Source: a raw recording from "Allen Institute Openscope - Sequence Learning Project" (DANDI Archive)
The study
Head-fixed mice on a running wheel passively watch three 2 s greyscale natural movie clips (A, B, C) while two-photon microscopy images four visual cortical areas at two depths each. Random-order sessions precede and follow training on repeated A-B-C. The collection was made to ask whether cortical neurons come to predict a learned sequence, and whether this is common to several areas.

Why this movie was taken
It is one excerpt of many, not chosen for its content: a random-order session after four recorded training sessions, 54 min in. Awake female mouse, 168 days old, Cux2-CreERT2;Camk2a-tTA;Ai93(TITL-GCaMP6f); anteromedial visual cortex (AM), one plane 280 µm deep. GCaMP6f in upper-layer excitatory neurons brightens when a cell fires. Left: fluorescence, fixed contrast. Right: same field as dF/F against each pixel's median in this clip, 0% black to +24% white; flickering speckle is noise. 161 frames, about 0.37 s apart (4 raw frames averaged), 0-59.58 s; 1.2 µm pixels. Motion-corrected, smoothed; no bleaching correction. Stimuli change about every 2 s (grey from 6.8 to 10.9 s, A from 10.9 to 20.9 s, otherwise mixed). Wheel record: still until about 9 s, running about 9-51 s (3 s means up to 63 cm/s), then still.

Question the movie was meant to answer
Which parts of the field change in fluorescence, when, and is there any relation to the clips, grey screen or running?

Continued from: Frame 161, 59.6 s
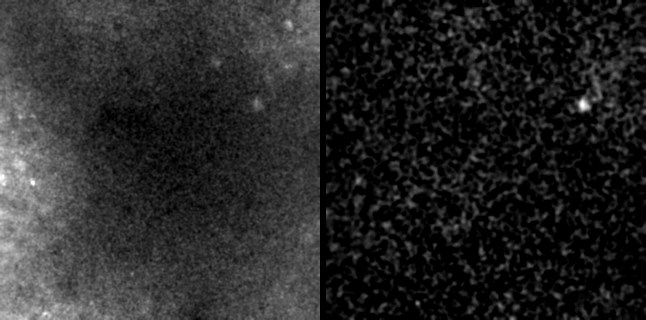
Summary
In upper-layer AM, Cux2-lineage excitatory neurons report spike-driven calcium entry as GCaMP6f brightening, which here faded with a time constant of about 1 s. Activity was sparse and passed between single cells. With the mouse still, a left-edge neuron was raised from 0.7 s and an upper neuron fired strongly at 3.0–3.4 s. The field was nearly silent under grey until an upper-corner neuron fired at 10.4–10.8 s, before clip A began and soon after running started. It burst again at 23.8–24.6, 26.1–28.3, 33.9–35.0 and 44.3–45.8 s, all during running. From 11.2 s a small lower-edge neuron brightened within about half a second of most A onsets. Two different left-edge neurons were active, the first mainly at 0.7–5, 17–21, 37 and 54 s, the second around 28–29, 32 and 47 s. A neuron beside the bright lateral region fired at 20.1, 39.8–41.0 and 50.3–51.4 s. After running stopped, the upper neuron burst again from 57.0 s, peaked at 57.7 s and was still clearing calcium at 59.6 s.

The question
Largely, for where and when: a dozen or more soma-sized sources change, each for one to a few seconds, while broad background changes stay within a few per cent and could reflect focus.

For the clips, one relation is clear. The lower-edge neuron rose after at least 8 of 11 A onsets and after none of the 19 B, C and grey onsets, by roughly 7–15%. In a recording of nearly the same plane in this mouse four days earlier, at rest throughout, the source at the matching position rose after 5 of 6 A onsets and none of 23 others. The other cells show no settled clip relation.

Grey did not reliably silence the field. The paired grey at 6.8–10.9 s and the grey at 54.9 s were quiet for most of their length, but cells fired during grey at 10.4, 27.6–28.7, 31.7–32.8 and 45.4 s. Neither the start nor the end of running recruited the population, although individual cells could still be modulated. Sequence learning cannot be judged from this clip.

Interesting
1. The lower-edge neuron seems to prefer clip A. Its response occurs during running here and at rest in the earlier recording, and follows different preceding stimuli, so it is probably sensory and stable over days rather than a prediction. Confidence is high for the A preference, moderate that it is one neuron, since the field edge cuts it. Test by tracing this cell through all A, B and C trials before and after training, including trials in sequence.

2. Clear upper-corner bursts came only during running, strong upper-neuron bursts only at rest. The matching corner position showed no burst in the earlier, stationary recording. In other work, AM contains cells correlated positively and negatively with running, with a negative average (PMC8967903). Confidence is low to moderate: bursts are few, and several also fell about 1 s into C (22.0, weakly, 23.8 and 33.9 s), so clip and running are mixed. Test by comparing event rates with running and pupil size across the session, matched for clip.

3. Both strong upper-neuron bursts began just after clip B appeared (2.8 and 56.9 s). However, B at 42.9 and 46.9 s, during running, evoked nothing, B at 50.9 s only a weak rise, and the matching position showed no clear response to five B presentations at rest four days earlier, where it rose during C instead. Chance is plausible. Test by aligning all its events to logged clip identity, against shuffled times.

4. A patch beside the upper neuron rose with both its bursts and declined in proportion to the soma. It could be a dendrite or a co-active second cell just out of focus; recurrence is fairly certain, identity is not. Test with a z-stack, sparse labelling and faster imaging.

